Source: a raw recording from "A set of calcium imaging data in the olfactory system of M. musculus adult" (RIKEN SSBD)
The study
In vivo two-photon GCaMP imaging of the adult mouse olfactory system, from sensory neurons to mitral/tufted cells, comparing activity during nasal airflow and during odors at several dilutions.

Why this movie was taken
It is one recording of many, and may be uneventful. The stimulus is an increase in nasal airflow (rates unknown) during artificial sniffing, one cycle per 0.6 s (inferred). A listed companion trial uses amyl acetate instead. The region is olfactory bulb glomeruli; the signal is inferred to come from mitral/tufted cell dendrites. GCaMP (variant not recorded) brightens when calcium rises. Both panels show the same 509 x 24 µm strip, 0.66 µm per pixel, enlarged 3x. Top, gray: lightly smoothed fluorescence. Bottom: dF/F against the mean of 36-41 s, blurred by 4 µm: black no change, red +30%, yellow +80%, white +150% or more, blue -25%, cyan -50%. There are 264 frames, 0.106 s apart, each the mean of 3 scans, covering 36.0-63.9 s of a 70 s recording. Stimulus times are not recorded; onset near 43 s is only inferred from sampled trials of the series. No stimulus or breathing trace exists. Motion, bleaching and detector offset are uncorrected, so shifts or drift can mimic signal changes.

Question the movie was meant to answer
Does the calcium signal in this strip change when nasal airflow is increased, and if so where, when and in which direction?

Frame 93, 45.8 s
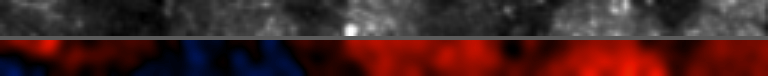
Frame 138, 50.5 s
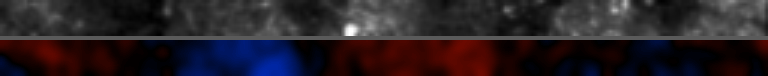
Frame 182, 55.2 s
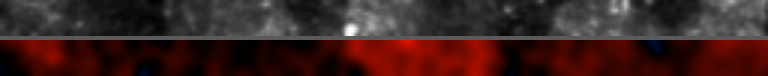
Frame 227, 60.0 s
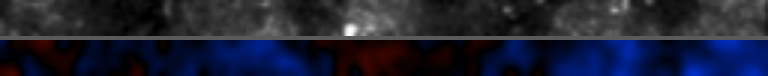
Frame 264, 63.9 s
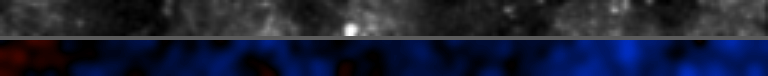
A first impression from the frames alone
The sustained rise adapts away, but the sniff pulses stay regular until an abrupt step down near 55.8 s. Seen: in the kymograph the flanking glomerulus is held high from about 43.6 s and has lost most of its sustained rise by about 47 s. It then shows regular positive bands, one per sniff, until about 55.2 s. These look more even than the baseline bands, several of which are faint or missing. From about 55.8 s the bands stay almost entirely below reference. Inference: airflow probably stayed high throughout, so the tonic component adapted (probably in sensory axons or by presynaptic inhibition) while the phasic component kept its gain or gained reliability. Adaptation would then subtract a constant level and leave the sniff-locked message intact. The undershoot would be that hidden subtraction, exposed when drive falls. The notes describe a return to the resting rhythm; this reading says 47-55.8 s is a distinct adapted state that only resembles rest.

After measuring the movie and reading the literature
Bulb adapts to stronger airflow, then undershoots
In one recording from a mouse's smell centre, three of six measured patches brightened when nasal airflow was probably raised, drifted most of the way back within seconds while still pulsing with every sniff about 30 milliseconds late, and fell below their starting brightness about 12 seconds later.

What could not be tested comes first: there is no airflow trace, no second airflow trial and no recording from the sensory axons. When the stimulus ended, and where adaptation arises, are inferences.

The movie shows glomeruli of a mouse olfactory bulb during regular artificial sniffs. Near 43.5 s several brighten. The first reader saw one lose its steady rise, go on pulsing, then drop below its starting level.

That is in the pixels. The kymograph glomerulus, D, peaks at +54%, decays with a time constant of 1.7 s to +2%, and steps down at 55.4 s, slightly earlier than stated. In all, 3 of 6 measured regions (B, D, E) step down by 15-17 points within about 0.2 s of each other; the other three do not exceed their ordinary fluctuations. Registration and sharpness are steady, so movement or focus is unlikely.

Was airflow still raised at 47-55 s? The sniff waveform gives a clue. In 5 of 6 regions it runs 28-36 ms late in this window, more than in any of 45 alternative windows, and in B, D and E it does not fade as the mean decays. One region was too noisy to tell. This makes a return to rest at 47 s unlikely. The delay is not peculiar to airflow, though: in the odor trial it appears in 2 of 6 regions, including one with no mean response. It could be neural or mechanical.

Several measurements go against the reader's account. Pulses are not more regular by amplitude; they look so because a small plateau lifts D's peaks above the black level. Adaptation is not simply subtraction: pulse size falls with the mean in 3 of 3 adapting glomeruli (18 sniffs each), and pulses shrink after the step. Undershoot does not track the amount adapted, and C1 adapts by 68% without undershooting.

In the one odor trial D repeats the whole pattern, B steps only to baseline, and E falls slightly without having responded.

Averaging three scans cannot produce a reversible delay or a step in half the regions. The excerpt does hide most of the pre-stimulus period and the end of recovery, and rest is defined by five seconds only.

Nearest in print is adapting, inhalation-linked glutamate input during odor; work on site disagrees. The likely source, Iwata and colleagues 2017, could not be opened; a later paper says it found larger amplitudes without phase change. This trace is probably in its Figure 4. What may be new is modest: an undershoot after airflow in 3 of 6 regions and a shared delay. A pressure trace with repeats would decide.

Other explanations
1. Flow returned to baseline near 47 s, and something else happened at 55.3 s. Against: sniff delay persists to the step. About 7%; a flow trace is needed.
2. Focus, motion, bleaching or laser change at 55.3 s. Against: at most 0.5 px, stable sharpness, A, C1 and C2 show no step beyond control. For: gap and dark tissue fall a few points, as scattered neuropil light would, and odor-trial E steps -4.3 without responding. About 3%.
3. 'Even bands' come from display: a small positive plateau lifts the peaks of D over the black level, and slow wander is a little smaller (per-cycle maximum SD 5.3 to 3.6). About 85%.
4. Undershoot is active inhibition or an OFF response rather than lingering adaptation. Not excluded: recovery is 1.1 points/s in B, 0.3 in D, absent in E. About 35% as contributor.
5. The delay is mechanical (pump or airway timing). Its near equality in 5 of 6 ROIs favours this; the unequal delays in the odor trial (B 7, E 26, D 5 with CI -5 to 14) argue for some neural share. About 60% for airflow.

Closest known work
Nearest opened: PMC8059884. Same: input to mitral/tufted dendrites adapts over successive inhalations, with tonic and inhalation-linked parts. Differs: odor, glutamate sensor; no below-rest step at offset in the passages read.
PMC12506969 (opened): summarises the likely source on airflow amplitude and phase.
PMC8474650 (opened): mitral/tufted output adapts more than sensory input to repeated odor, so the bulb contributes. Same level; repeated 3 s odors, not flow.
PMC4585128 (opened): 30 s odor habituates mitral/tufted glomeruli, attributed to periphery. These two disagree on site, which is untested here.
PMC3027679 (opened): cells locked to imposed nasal airflow in rat; no adapted state in passages read.
PMC7378796 (opened): source saw phase advance with airflow frequency.
PMC6397952 (opened): increments and decrements of odor concentration signalled by spikes.
PMC13116878 (opened): airflow-dependent basal map. PMC3578271 (opened): OFF and inhibited juxtaglomerular cells. PMC6597857 and PMC11908152, opened: less close.
Not open: PMC6596517, PMC11753175.
Left as new: adaptation of the mean with sniff pulses under raised airflow rather than odor, the below-rest step in 3 of 6 ROIs, and the shared delay in 5 of 6; none seen in the passages read, and the source itself unread.

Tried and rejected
Return of flow at 47 s (disfavoured by the persistent delay). Global artefact at 55.3 s (disfavoured). More regular pulses (not supported by CV). Pure subtraction (against, 3 of 3 slopes positive). Undershoot proportional to adaptation (not supported, n=3). Undershoot in every adapting glomerulus (against: C1). Fall confined to responders (against: odor-trial E). Delay unique to airflow (against: odor-trial E 26 ms, B 7 ms). Delay restricted to glomeruli (gap shows 33 ms, not distinctive in rank). Early phase figures in a check included drift from an assumed 0.6 s period; corrected in checks. My first report called B a neighbour of D (C lies between) and said C1 waveforms alone matched; both corrected. Excerpting and averaging: frames are means of 3 scans, cannot create a delay that reverses, but give only 5.7 samples per sniff; the clip omits 0-36 and 64-70 s, so full recovery and earlier drift are unseen; 36-41 s as reference sets where zero lies, so 'below rest' means below those 5 s. A check opened a wrong paper by number.

